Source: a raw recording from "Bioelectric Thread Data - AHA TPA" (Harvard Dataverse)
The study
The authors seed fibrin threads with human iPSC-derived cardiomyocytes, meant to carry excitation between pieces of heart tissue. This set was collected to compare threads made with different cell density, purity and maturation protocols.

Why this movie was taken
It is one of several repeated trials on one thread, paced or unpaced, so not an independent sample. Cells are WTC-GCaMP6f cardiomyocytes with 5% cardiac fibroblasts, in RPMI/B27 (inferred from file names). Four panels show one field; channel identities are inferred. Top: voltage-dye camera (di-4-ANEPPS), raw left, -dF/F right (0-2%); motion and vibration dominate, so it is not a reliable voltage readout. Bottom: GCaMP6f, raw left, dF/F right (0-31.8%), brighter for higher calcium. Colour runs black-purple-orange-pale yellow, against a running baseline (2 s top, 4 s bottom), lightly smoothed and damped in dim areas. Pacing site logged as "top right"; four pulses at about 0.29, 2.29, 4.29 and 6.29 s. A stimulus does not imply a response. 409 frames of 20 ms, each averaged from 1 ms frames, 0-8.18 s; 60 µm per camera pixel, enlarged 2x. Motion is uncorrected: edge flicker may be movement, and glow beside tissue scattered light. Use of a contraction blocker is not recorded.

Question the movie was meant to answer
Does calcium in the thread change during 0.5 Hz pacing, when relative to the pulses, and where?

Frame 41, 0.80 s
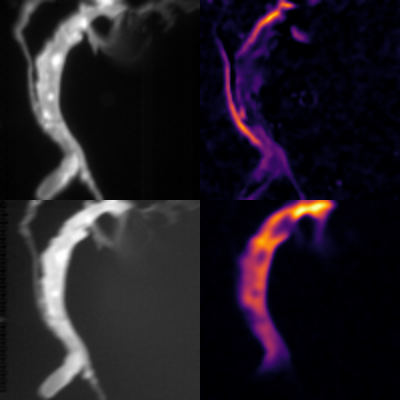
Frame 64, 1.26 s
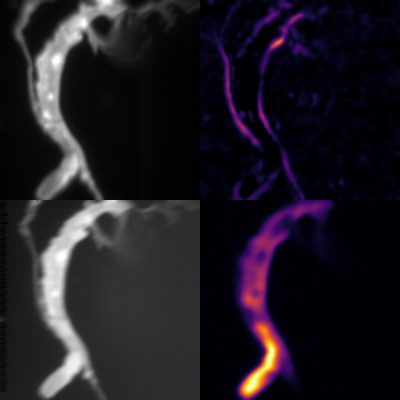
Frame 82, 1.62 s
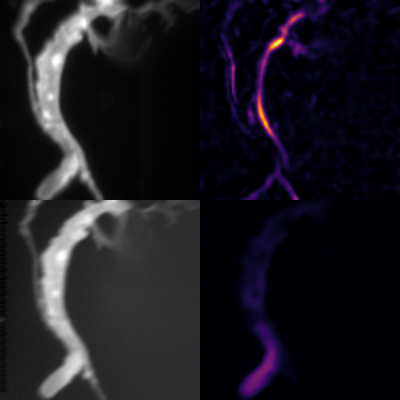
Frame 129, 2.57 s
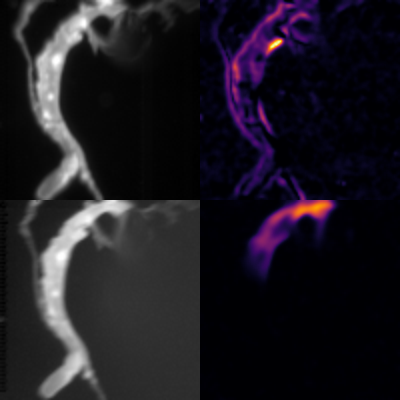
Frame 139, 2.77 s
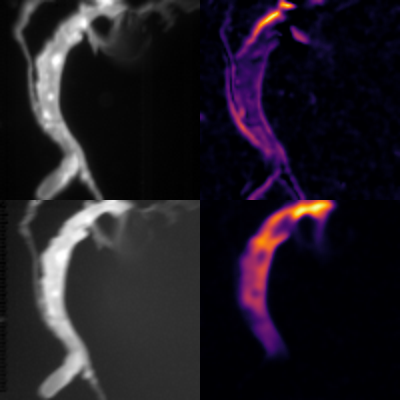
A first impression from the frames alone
A narrow weak segment behaves as a functional border, and the unpaced beats start there. Seen: in every beat a dim band lies between moderate mid-thread GCaMP6f and the much stronger fork. The change across it is step-like, clearest in decay (1.38, 3.39, 5.37, 7.48 s), when tissue above is nearly recovered and tissue just below is still high. My notes record that its centre activates about 0.04 s late while the inner margin carries the front on, and that two unpaced recordings start here. Inference: a poorly coupled or cell-poor junction between two tissue populations would give weak signal, local delay and a step in kinetics. It could also shelter a pacemaker group from the current drain of its neighbours. From sinoatrial physiology, partial insulation is known to help small pacemakers drive larger tissue. That the same applies here is a guess.

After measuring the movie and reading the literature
Heart-cell thread beats start at a dim spot
In one thread of lab-grown human heart cells, both unstimulated beats we saw began at the same dim half-millimetre spot, but that spot is not a clear border: the beat crosses it with no net delay at slow pacing, and calcium recovers at nearly the same speed on both sides.

Coupling, cell content and automaticity cannot be measured here, and there are only two unpaced beats, all from one thread. What follows is where signals are, not why.

The weak segment is real. In 12 of 12 slowly paced beats, calcium change falls to about 16% of resting signal at 4.5 mm along the thread, against 24% just above and 27% just below. Summed across the thread in 004 it also falls, while resting fluorescence and width show no dip. Motion is below a tenth of a pixel. Missing or poorly responding myocytes would explain this, but that is inference.

Both unpaced beats start there, at 4.38-4.50 mm at every threshold tried, and run both ways. Two further signs hint at different cells. Under pacing the spot peaks 13-35 ms before tissue half a millimetre above, in 12 of 12 beats, though the wave reaches it later. When it starts the beat it reaches only 0.70 and 0.78 of its mean paced amplitude. That comparison is confounded by rest and probably recording order, and the ratio is not flat elsewhere (0.85-1.20).

A border is not supported. The segment lights up late (51-58 ms over 0.4 mm), then the next stretch catches up (10-12 ms), in 12 of 12 beats. Crossing 1.2 mm takes 92 ms, against 95 above and 90 below. The inner side leads by 34-40 ms in all 12, so the front appears to pass there. Scattered light may inflate the lag.

The step in decay is mostly amplitude and arrival time. Divided by its own peak, the signal rises gradually toward the fork in paced beats and nearly matches on the two sides in unpaced ones. Against my reading, the calcium pulse is 35-52 ms longer above than below in 5 of 5 files, and in unpaced beats the band recovers slightly more slowly than either side.

At 1.75 Hz, 11 of 11 followed waves cross. The segment slows to 218 ms at worst, but clearly more than upstream tissue in only one wave. Two of 14 waves are lost about 3 mm away, after lengthening delays. That site is the weaker link.

The likeliest reading is a low-signal patch holding or touching the leading cells in continuous tissue; chance co-location remains possible. That weak coupling helps a small source is known (PMC6864514, PMC4244803). Left as new is one human-thread case. The record does not report it and no source paper was found. More unpaced beats and Cx43, troponin and HCN4 staining would decide.

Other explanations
1. Poorly coupled functional border between two populations, sheltering a pacemaker (first reader's). For: origin in the band, local lag, inner lead, small half-width difference. Against: no net delay, no sharp kinetic step, no resting-fluorescence dip, fast waves cross. Strong form about 10%; the weaker form, partial sheltering, is under novel_case.

2. Chance: automatic cells happen to lie near a dim patch. For: 2 beats, one thread; deeper midline dips at s 1.3 and 2.65 start no observed beat. Against: early calcium peak under pacing (12 of 12) and an amplitude drop at the source (2 of 2). About 25%; not separable from the best explanation with these data.

3. Motion, focus, colour scale, smoothing or averaging. Frames are 20 ms averages, lightly smoothed, on a running baseline. Against: the dip, lag and amplitude drop are present in the raw panel, background-subtracted without the display baseline; flow recovers imposed 0.1-1 px shifts. The dip at s 2.65 shows no extra lag (29-33 ms), but that at s 1.3 shows 38-42 ms, so a dim midline can go with a lag elsewhere. Under 3% for dip and origin; scattered light could inflate the local lag, perhaps 25%.

4. The apparent decay step is amplitude and arrival time plus a lower resting denominator below. For: normalised values. Against being all of it: half-width 35-52 ms longer above in 5 of 5 files. About 85% for most of it.

5. Hidden stimulus or light trigger. Trigger channel empty; onsets about 6.1 and 2.8 s. Under 5%.

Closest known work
Nearest opened: PMC6864514 (passages): TBX18 pacemaker spheroids; reduced coupling and less physical contact helped a source drive its sink, with calcium activation mapping. Same: the source-sink idea. Differs: engineered source, rat cells, designed geometry. Left as new: two natural origins at a low-calcium patch of a human thread, with early peak and lower source amplitude; coupling untested.

PMC4452796 (opened, passages): neonatal rat monolayers; changing activation sites; argues that lower Cx43 and more local automaticity favour regional initiation. Differs: 2D rat; the passages read show no co-location with a dim patch.

PMC5877903 (opened, passages): model of how pacemaker-cell density and clustering affect monolayer automaticity. Differs: simulation.

PMC4244803 (opened, passages): review of sinoatrial insulation, exit pathways and source-sink balance.

PMC6004416 (opened, passages): stem-cell cardiomyocytes on fibrin microthreads, Cx43, conduction velocity 3.69 to 24.26 cm/s from 2-3 regions. Same: preparation type. Differs: the passages read give no origin map.

PMC9830584 (opened, passages): low-cost mapping of hiPSC-CM; not this result.

PMC9750028 (not opened; abstract opening seen): coupling and heterogeneity in sinoatrial models.

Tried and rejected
Motion as cause of the dip or lag: optical flow with imposed-shift controls and an edge-shift estimate; at most 0.08 px, no effect.
Saturation: about 0.01% of pixels.
Anatomical narrowing: the thread is narrowest at s 5.2-5.4 mm (0.48 mm), below the band (0.63 mm).
Sharp kinetic step: normalisation removes most of it; a small graded half-width difference remains.
Preferential slowing of the band at 1.75 Hz: clear in only 1 of 11 waves; dropped from my first draft's claim.
Precursor calcium events at the origin: none above noise; maximum 0.8% and 0.3%, thread median 0.7% and 0.3%. Smaller events would be missed.
Band as weakest link: at 1.75 Hz delays over s 1.3-1.9 run 70, 166, drop, then 53, 170, drop.
Dip uniqueness: midline dips at s 1.3 and 2.65 are deeper. They straddle bright spots or a gap, so they are imperfect controls.
Source amplitude drop as unique: from s 2.75 down the raw ratio is lowest at 4.25-4.5, but it is also 0.85-0.88 at s 2.5 and rises to 1.20 near the fork, so it is not flat elsewhere.

